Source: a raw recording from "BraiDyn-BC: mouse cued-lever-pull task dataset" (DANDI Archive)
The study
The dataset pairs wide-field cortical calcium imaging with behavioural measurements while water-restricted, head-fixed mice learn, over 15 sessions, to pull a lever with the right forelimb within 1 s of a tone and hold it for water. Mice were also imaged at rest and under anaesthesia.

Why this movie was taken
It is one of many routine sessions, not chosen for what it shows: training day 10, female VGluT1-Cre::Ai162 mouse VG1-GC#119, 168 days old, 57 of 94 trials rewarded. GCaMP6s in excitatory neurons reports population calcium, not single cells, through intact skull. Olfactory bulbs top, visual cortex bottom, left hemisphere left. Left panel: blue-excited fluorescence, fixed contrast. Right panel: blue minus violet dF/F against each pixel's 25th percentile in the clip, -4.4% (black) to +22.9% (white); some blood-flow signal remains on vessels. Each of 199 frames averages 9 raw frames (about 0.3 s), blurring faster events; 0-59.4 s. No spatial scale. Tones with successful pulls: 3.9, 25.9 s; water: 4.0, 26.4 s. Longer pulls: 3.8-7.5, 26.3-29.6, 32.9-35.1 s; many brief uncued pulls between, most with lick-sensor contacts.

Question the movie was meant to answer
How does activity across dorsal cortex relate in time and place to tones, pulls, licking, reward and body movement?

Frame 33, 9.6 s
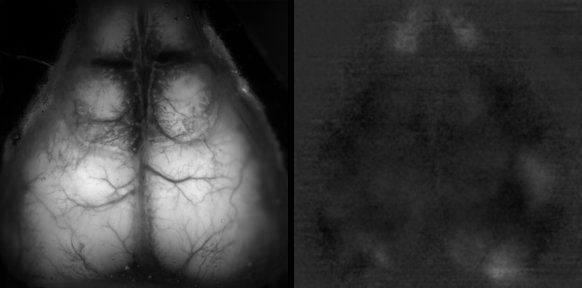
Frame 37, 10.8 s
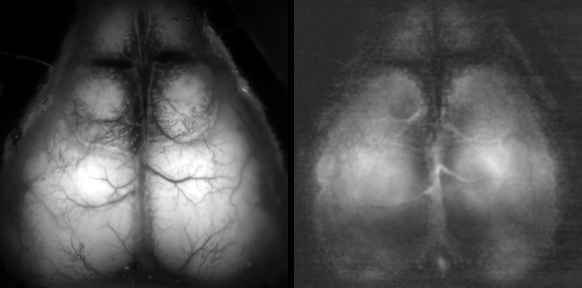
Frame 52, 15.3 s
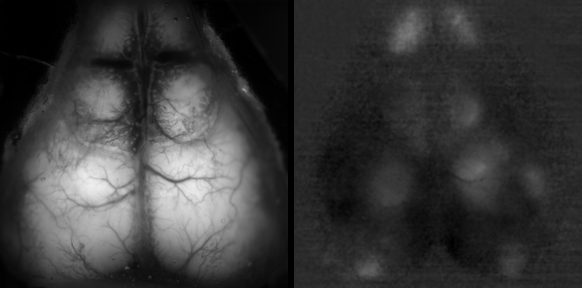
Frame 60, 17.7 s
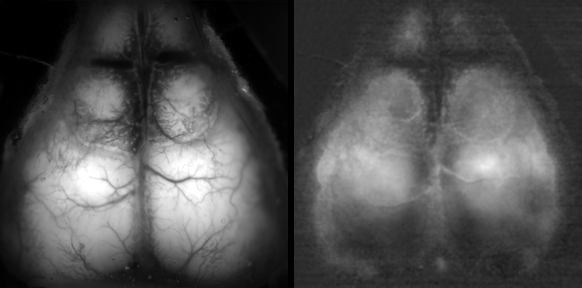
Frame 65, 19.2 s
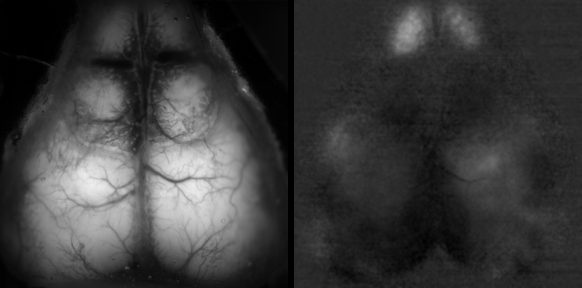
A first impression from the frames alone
Both 'successful' cued pulls may have been self-initiated pulls that the tone happened to overlap. Recorded times put the first rewarded pull at 3.8 s and its tone at 3.9 s, so the pull seems to start with or before the cue. A right visual focus is already bright at 3.3 s. Before the second tone (25.9 s), posterior visual activity and dark paired limb patches are visible at 25.2 s, resembling the pattern before later uncued pulls. At 26.1 s the notes found no broad tone response. Gaps from lever release to the next pull are about 3.3 and 4.4 s for these trials, within or near the roughly 2-4 s typical of uncued pulls. Inference: the cortex was already on its route to a spontaneous pull, so some rewarded trials on day 10 could be chance hits. Only two trials are seen, and event times are rounded.

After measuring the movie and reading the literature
One of two rewarded pulls preceded its tone
One of this mouse's two rewarded lever pulls started too early to be a reaction to the tone, and because the mouse often pulls by itself after about 3 seconds of quiet, just when the task sounds its tone, some rewards may come from timing, although counts from all mice hint that the tone also helps.

The test that would settle this, all 94 trials of the lever trace, could not be run, and its one-minute version leans against pure timing. What survives is narrower than the first reader's claim: 1 of 2 rewarded pulls here was not a reaction to its tone.

The record lists pull 1 at 3.8 s and its tone at 3.9 s. Rounding may change the order, but leaves no time to hear and react. Pull 2 starts 0.4 s after its tone, a normal reaction time, following a gap of 4.4 s, longer than any uncued gap in the clip. It cannot be assigned. The cortical rise follows pull onset by about 0.29 s in the cued and uncued pulls alike.

The pre-tone pictures are real but do not show a route to a pull. The right visual focus and the posterior flash both precede their tones, yet the 12 uncued pulls share no common map, and the two cued pulls match the uncued average no better than random moments may. The posterior activity is unusual before pulls. Only quiet limb cortex recurs.

The schedule makes chance hits plausible in this mouse. Tones come 3-4 s after a trial, and any pull postpones them. In its two task clips, uncued pulls are rare at 1-2 s of quiet (1 in 25.6 s) and frequent after 3 s (12 in 6.6 s). I infer that about 83% of tones (60-96%) would be followed by a pull within 1 s without any cue effect, so 57 of 94 rewarded does not alone show listening. The other three mice lack such a rise, so the claim stays with one mouse.

Against it: post-tone pulling is about three times the matched rate both in mouse 119 (p=0.047; 0.027-0.154 with rounding jitter) and in the other three together (p=0.058). All five of mouse 119's tones were met within about 0.45 s, a 5% event without a cue effect. Too many answers fall near zero even for timing (3 of 5, p=0.09). Timing plus a cue effect fits best.

Nine-frame averaging cannot create the event times, but it blurs anything within 0.3 s, so a brief tone response could be missed. Clips begin 3.9 s before a tone and last a minute, so rates may not represent the session. Whether the mouse learned the interval is untested.

Learned 3-s lever pulling is known (PMC9671502), and a preprint abstract links cortical phase at a cue to pulling. New is only the warning for this mouse's hit rate.

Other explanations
(1) Genuine tone reaction. For: 0.4 s is a plausible latency, gap 2 exceeds all uncued gaps, post-tone hazard is about 3-fold higher in both groups, all 5 tones in mouse 119 were met within about 0.45 s (5% without a cue effect). Against: cannot produce pull 1. About 0.6 for pull 2, under 0.1 for pull 1. (2) Rounding or a different pull threshold in the event list. A pull past 1 mm before the tone should have postponed it, so pull 1 probably crossed threshold as the tone fired. The order may change; it remains too early for a reaction. (3) Excess of near-zero answers: 3 of 5 at 0.1 s or less in mouse 119, 1.2 expected, p=0.09; neither constant timing nor hearing explains it well, and an event-timing convention (cue times are assigned to the earlier frame, lever positions averaged) shifts by only about 1/30 s. (4) Pre-tone visual activity as preparation: not supported. (5) Fixed frame-event offset: an offset of 0.1-0.3 s could make the frame-86 flash a tone response; no drift was found, and similar flashes occur at 19.8 and 47.1 s far from tones. It cannot change tone-to-pull order. (6) Blood-flow residue: affects midline vessels, not the foci.

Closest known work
Nearest opened: PMC9671502 (passages). Head-fixed mice, self-initiated lever pulls for water, wide-field calcium; 4 of 6 learned a 3-s lockout with inter-pull peaks at 3 s; limb cortex most informative before pulls, visual least; repeated pulls impose oscillations. Same: pulls timed near 3 s and limb cortex cycles. Differs: no tone, so no chance hits. PMC13738511 / PMC13746218 (opened, abstract only): phase of a resting rotational cortical mode at a randomly timed cue predicts whether the mouse pulls. Same: ongoing state governs cued pulls. Differs: abstract names neither this dataset nor schedule-made hits. PMC12307678 (opened): the rule, no test. PMC12458481, PMC13418543 (search results only): spontaneous against cued presses in striatum. Left as new: only that in one BraiDyn-BC mouse the tone falls where self-paced pulling peaks, so its hit rate needs a chance correction.

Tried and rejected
Pre-pull template: absent even among uncued pulls. Tone-alone control in rec_16130826: after its 3 misses the whole cortex changed by 14.7% (98th percentile of tone-free times), 3.4% (82nd) and -6.2% (8th); the measure can see rises, but no response on one trial proves little. Three misses in one other mouse cannot test whether pre-tone activity predicts success. Extending the timing claim to other mice: rejected, no comparable 3-s rise. Absence of the rhythm at rest: dropped, too few pulls. A pooled four-mouse hazard ratio (1.9, p=0.058) mixes mice with different rates, so the grouped ratios are preferred. One of the 8 post-tone pulls in the other mice comes 1.0 s after a tone scored as missed.

